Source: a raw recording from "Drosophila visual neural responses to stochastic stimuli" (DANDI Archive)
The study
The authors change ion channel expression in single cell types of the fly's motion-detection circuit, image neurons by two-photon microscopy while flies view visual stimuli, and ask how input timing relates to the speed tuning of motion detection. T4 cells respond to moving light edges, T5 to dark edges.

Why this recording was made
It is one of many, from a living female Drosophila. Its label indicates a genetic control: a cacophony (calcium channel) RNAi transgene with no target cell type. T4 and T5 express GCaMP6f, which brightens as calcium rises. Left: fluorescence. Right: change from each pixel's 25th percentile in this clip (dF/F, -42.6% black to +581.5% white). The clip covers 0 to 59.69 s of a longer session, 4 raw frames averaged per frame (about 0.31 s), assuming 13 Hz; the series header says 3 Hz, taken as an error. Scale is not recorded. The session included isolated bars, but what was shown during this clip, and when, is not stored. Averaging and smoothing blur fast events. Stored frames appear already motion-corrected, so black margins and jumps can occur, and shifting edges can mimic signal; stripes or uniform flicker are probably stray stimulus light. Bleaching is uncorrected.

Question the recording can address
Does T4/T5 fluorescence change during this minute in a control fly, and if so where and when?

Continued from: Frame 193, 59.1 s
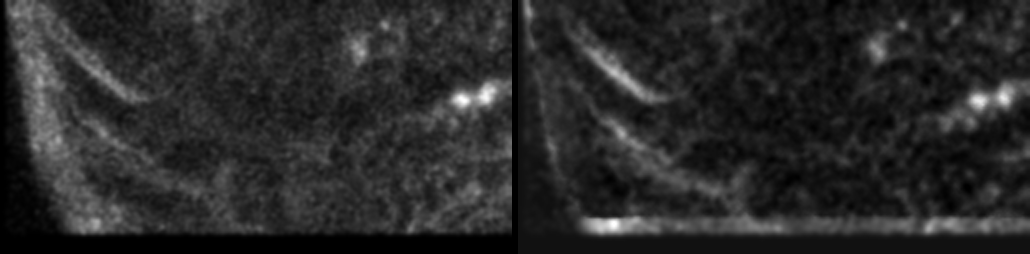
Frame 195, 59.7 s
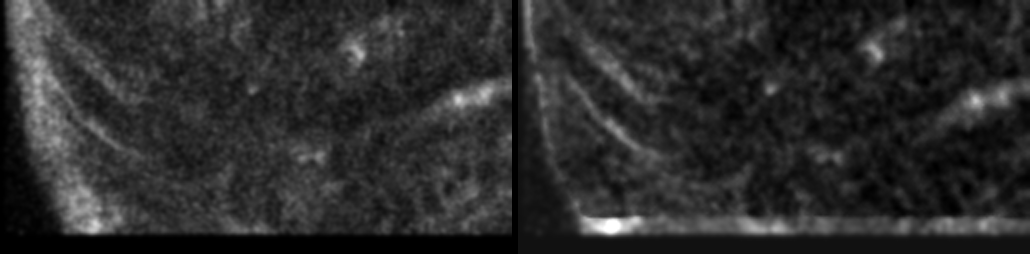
T4 or T5 neurites near the side edge are probably starting to clear calcium. The two intense spots dim nearly in place from 59.1 to 59.7 s, leaving a weaker oblique streak along the same line, while the image border stays almost still. That suits falling GCaMP6f signal better than sideways motion.

The two slender processes beside the marginal band do not change together. One fades and blurs, whereas its neighbour sharpens and peaks at 59.4 s, then dims. Different calcium timing could explain this, but changing outlines suggest some tilt. The band itself rises to about twice rest along its middle at 59.4 s, and its base follows by 59.7 s. Its outer rim adds some movement, but a broad rise like that of 10.2 to 11.1 s is probably calcium. The spot at the ring's former place holds its brightness, and a small spot and weak patch emerge nearby, too faint to establish a front.

Over this minute, then, the control fly's T4/T5 signal does change, in local bouts starting roughly 12 s apart after the opening quiet. Other control flies brighten at nearly the same times, so a repeated visual stimulus is the likeliest cause, but without its record neither direction nor edge preference can be assigned.

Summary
T4 and T5 neurons combine differently timed inputs from neighbouring visual points, so each is excited most by one direction of motion. Excitation admits calcium, which GCaMP6f reports with a lag. Here the cells stayed near rest for about 8 s, then neurites brightened in bouts starting near 9, 21.5, 33, 45.5 and 58 s. Four bouts contained a steady front crossing most of the view in about 2 s. It moved away from the marginal band in the first (11.4 to 13.5 s) and second (23.4 to 25.8 s), and toward it, along a separate track, in the third (33.5 to 35.7 s) and fourth (45.8 to 47.7 s). A front also ran along the marginal band in the first and third bouts, in opposite orders, but not in the second and fourth. The fifth repeats the opening of the first. Most sites lost half their signal within 0.3 to 0.9 s. The neuropil rested before the first bout, from 27.7 to 32.9 s and from about 50 to 57 s, but stayed raised between bouts one and two, and three and four. Other control flies brighten at nearly the same times, so a repeated stimulus crossing neighbouring receptive fields is the likeliest cause. Small brain movements accompany several onsets.

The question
Yes for whether, where and when. Fluorescence changes in restricted groups of neurites: from quiet at 0.0 s, to a lobed cluster at 12.6 s, an oblique process and cluster at 33.8 s, sites near the band and side edge at 36.0 s, and fading spots at 59.7 s. These signals appear in raw fluorescence as well as dF/F; the strip along the image border is motion and does not count. Calcium is the best explanation because a process faintly visible at rest brightens nearly threefold in place, sites fade within preserved outlines, and resting anatomy is nearly unchanged across the first two bouts. Three of four other control flies follow the same time course closely, and the fourth more weakly. The stimulus itself is not stored, so direction, edge polarity and T4 or T5 identity cannot be assigned. No RNAi effect can be read from controls.

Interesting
1. The front reverses between the second and third bouts and shifts to a different track. This could be opposite motion recruiting terminals in another lobula plate layer, as known for T4 and T5 (PMC6361130). Three other control flies also reverse between the first and third bouts. The reversal is near certain; the layer reading is moderate. The stimulus log and a layer marker would test it.

2. The marginal band joins the first and third bouts but not the second and fourth. It may be the dendrite layer of one cell class, T4 or T5, driven by one edge polarity, while the stimulus alternates polarity. Confidence is low to moderate. T4-only or T5-only expression with single bright and dark edges would settle it.

3. Some activity falls outside the fronts. Compact lobes light near 18.5 to 19.7 s and again at the same site near 42 s, and the side-edge spot stays bright from about 35 s until after 38.5 s. It could reflect sustained drive, slow calcium clearance, this fly's own behaviour or tissue drifting into plane. Confidence is low. Volumetric imaging with a calcium-insensitive red marker would separate these.

